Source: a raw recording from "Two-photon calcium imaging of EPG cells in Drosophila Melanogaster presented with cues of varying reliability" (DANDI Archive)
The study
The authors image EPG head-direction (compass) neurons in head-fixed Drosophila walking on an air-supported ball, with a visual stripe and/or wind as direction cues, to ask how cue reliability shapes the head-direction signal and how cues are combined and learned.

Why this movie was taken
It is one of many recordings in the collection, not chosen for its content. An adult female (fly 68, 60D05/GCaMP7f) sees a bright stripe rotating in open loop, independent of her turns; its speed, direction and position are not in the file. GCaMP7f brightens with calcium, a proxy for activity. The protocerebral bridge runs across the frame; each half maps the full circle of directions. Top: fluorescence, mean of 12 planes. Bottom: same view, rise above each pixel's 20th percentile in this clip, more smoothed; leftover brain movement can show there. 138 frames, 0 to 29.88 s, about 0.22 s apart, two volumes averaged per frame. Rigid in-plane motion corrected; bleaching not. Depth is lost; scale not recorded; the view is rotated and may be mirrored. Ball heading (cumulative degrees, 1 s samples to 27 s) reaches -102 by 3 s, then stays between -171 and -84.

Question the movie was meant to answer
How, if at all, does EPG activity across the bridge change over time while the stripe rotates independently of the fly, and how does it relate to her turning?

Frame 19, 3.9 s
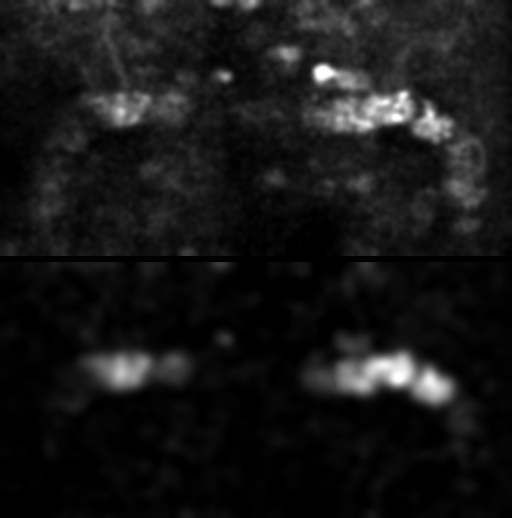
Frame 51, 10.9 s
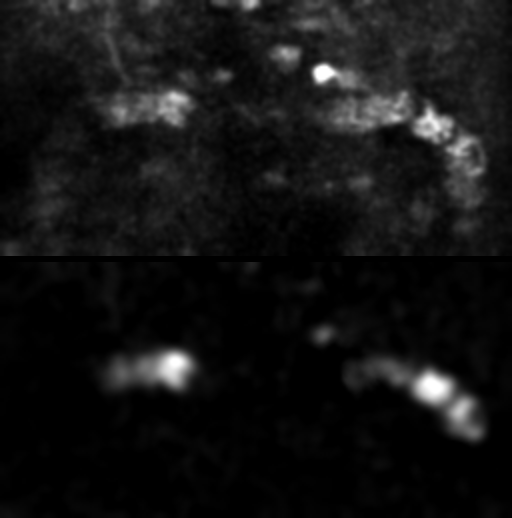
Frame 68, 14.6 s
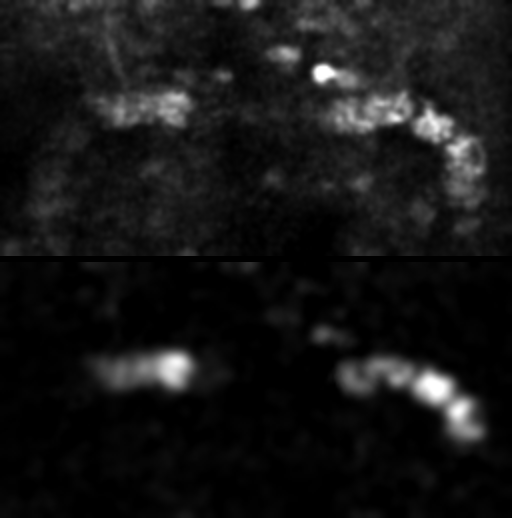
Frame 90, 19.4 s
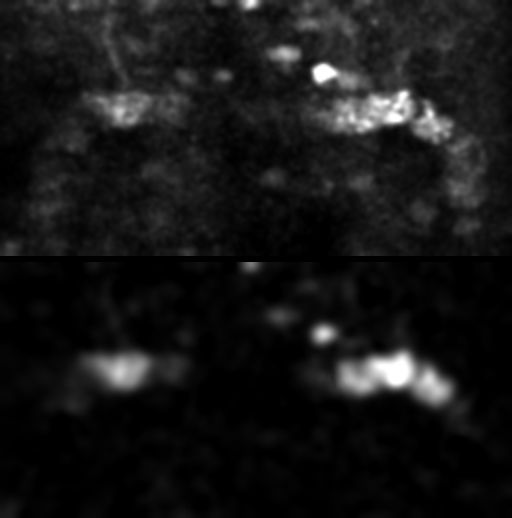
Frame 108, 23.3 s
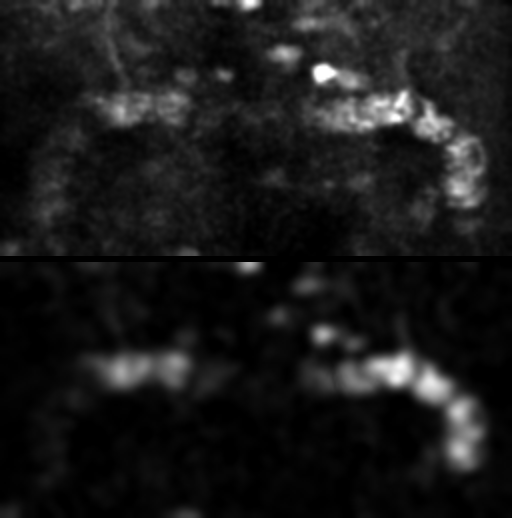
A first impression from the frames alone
The compass slides out to the seam but returns by handover: two separated EPG groups coexist before one bump re-forms. Seen: on each later return, one group steps back one to two glomeruli from the seam while a separate group appears on the far side and becomes the new bump. At 14.4 s, for example, one half holds a midline-side group and a lateral group with a dim gap between them. The outward trip is a more continuous slide. Known: a ring attractor with broad inhibition should hold one bump, and a strong distant input can make it jump. Inference: visual input at one phase of the stripe cycle supports two headings or moves abruptly, so the bump is replaced rather than pushed. A gap in the display, a visual map learned with two preferred offsets, or a stripe step could do this. GCaMP7f decay and averaging of two volumes would lengthen the overlap, but decay alone does not explain why the far group rises before the intermediate glomeruli do.

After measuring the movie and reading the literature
Fly's compass briefly points two ways each cycle
In one 30-second recording from one fly watching a circling stripe, the brain's direction signal did not simply slide round: in six of six returns two separate groups of compass cells were strongly active together for a few tenths of a second before one signal re-formed; why is not known.

The link to the stripe could not be tested: its position is not in the file, and neither unaveraged volumes nor separate planes were supplied. What follows is a pattern in one fly and one movie, with an inferred cause.

Compass (EPG) neurons are expected to hold one bump of activity. I unrolled the bridge, scaled each putative glomerulus to its own range and followed the bump around the ring. On five of six outbound legs it slides smoothly. It then does not simply wrap round. It steps back from R2 through R3 to R4, and a second group lights at R7 while R4 is still high. In 6 of 6 returns both exceed 70% of range, with a trough between them for 2-4 frames. Both R5 and R6 are dark between them in 5 of 6.

Some results limit this. The far group precedes R6 in 6 of 6 returns but R5 in only 4 of 6, so two returns are partly a step-by-step advance. Both bridge halves show two peaks in the same frame in 4 of 6 returns with equal bins, and 3 of 6 with glomerular regions. R8 sometimes lights before R7, so a faint passage through the seam is possible. One outbound leg also splits, at 23.8-24.6 s.

Could the processing make it? A jump blurred by calcium decay and two-volume averaging gives at most half range for both groups at once; the data give 0.71-0.85. That bound assumes a linear indicator. Averaging 12 planes could overlay structures at different depths; agreement between halves argues against it in some returns but cannot exclude it. The 30 s excerpt holds only six returns. In-plane motion was small.

The far group rises at regular intervals (SD 0.13 s) while heading differs by 74 degrees between returns, and once with heading constant. This suggests the stripe, not turning, and the period is near a 90 deg/s lap. A plausible cause is that the stripe leaves effective vision, the bump relaxes back, and reappearance ignites a distant group. The same laboratory treats cues behind the fly as unseen (PMC9729112). A missing panel, a double offset or seam passage remain open.

It does not generalise here: 0 of 3 testable other movies pass with both halves, including the same fly under a slower sweep, which shows only a weak shoulder, and a second fly with nearly the same period.

The source passages I read do not report it, and a single-peak fit would hide it; Extended Data Fig. 7 was not viewable. The nearest opened paper, PMC5306390, already describes bumps jumping to moved or competing cues. What is left as new is the measured overlap of two groups under one stripe in one fly.

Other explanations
1. Indicator decay plus two-volume averaging of one bump jumping R4 to R7. Simulated instantaneous jumps (tau 0.15-0.8 s) give at most min 0.50 and sum 1.0, against 0.71-0.85 and 1.61-1.86. This assumes linearity and equal peak amplitude; indicator saturation, range scaling or brief overshoot could raise the observed values. About 5%.
2. One narrow bump crossing dim intermediate glomeruli. R6 is bright and lags in 6 of 6. But R5 does not lag in handovers 4 and 5, so those two are partly a step-by-step advance. As the whole account, <5%.
3. One-way travel R2-R1-R8-R7 through the dim seam, with R4 as a side group. R8 precedes R7 in cycles 1 and 6. About 15%.
4. Removed top-row LED panel on the fly's right changing the stripe. About 10%; needs azimuth.
5. A visual map with two offsets at one azimuth. About 15%; no learning history in the clip.
6. The fly's own turning: disfavoured; a handover occurs at 10.3 s with heading constant near -95, though heading is sampled only at 1 s.
7. In-plane brain motion: rejected; axial motion could not be tested.

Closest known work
Nearest opened: PMC5306390 (passages), a model paper restating fly data: the bump slides or jumps to a moved cue, locks to one of two stripes and sometimes switches. Same: input makes the bump jump. Left as new: two groups measured together at the jump, with one stripe, in 6 of 6 returns of one fly.

PMC9729112 (passages opened): same lab, open-loop bar at about 18 deg/s; positions 150-210 degrees excluded as unseen. Bears on mechanism; two groups not described in those passages.

PMC12321575 (passages opened): source; cue shifts that the bump follows or ignores; single-bump fit.

PMC11446847 (passages opened): ER4d predicted to cover the whole visual field; anatomy only.

PMC4704792 and PMC7753972: tried, not available. PMC9584540 and PMC5328262: abstract openings only. The optogenetic flow-or-jump study (Kim et al. 2017) is recalled, not tested, and may be closer.

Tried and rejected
Decay and frame averaging (simulation), dim intermediates, in-plane motion, repeated frames, saturation, turning as trigger. A one/two von Mises fit script crashed before its fits and was replaced by the dip test. The dip test detects events visible by eye in the main movie (frames 48-49, 66-67) and fires in 1 right-half and 0 left-half frames of 183 in the closed-loop movie. Fly 63 showed broad contiguous jumps, not separated peaks in both halves. My first draft said that all intermediates fill last; per-cycle times do not support that for R5 and L5.

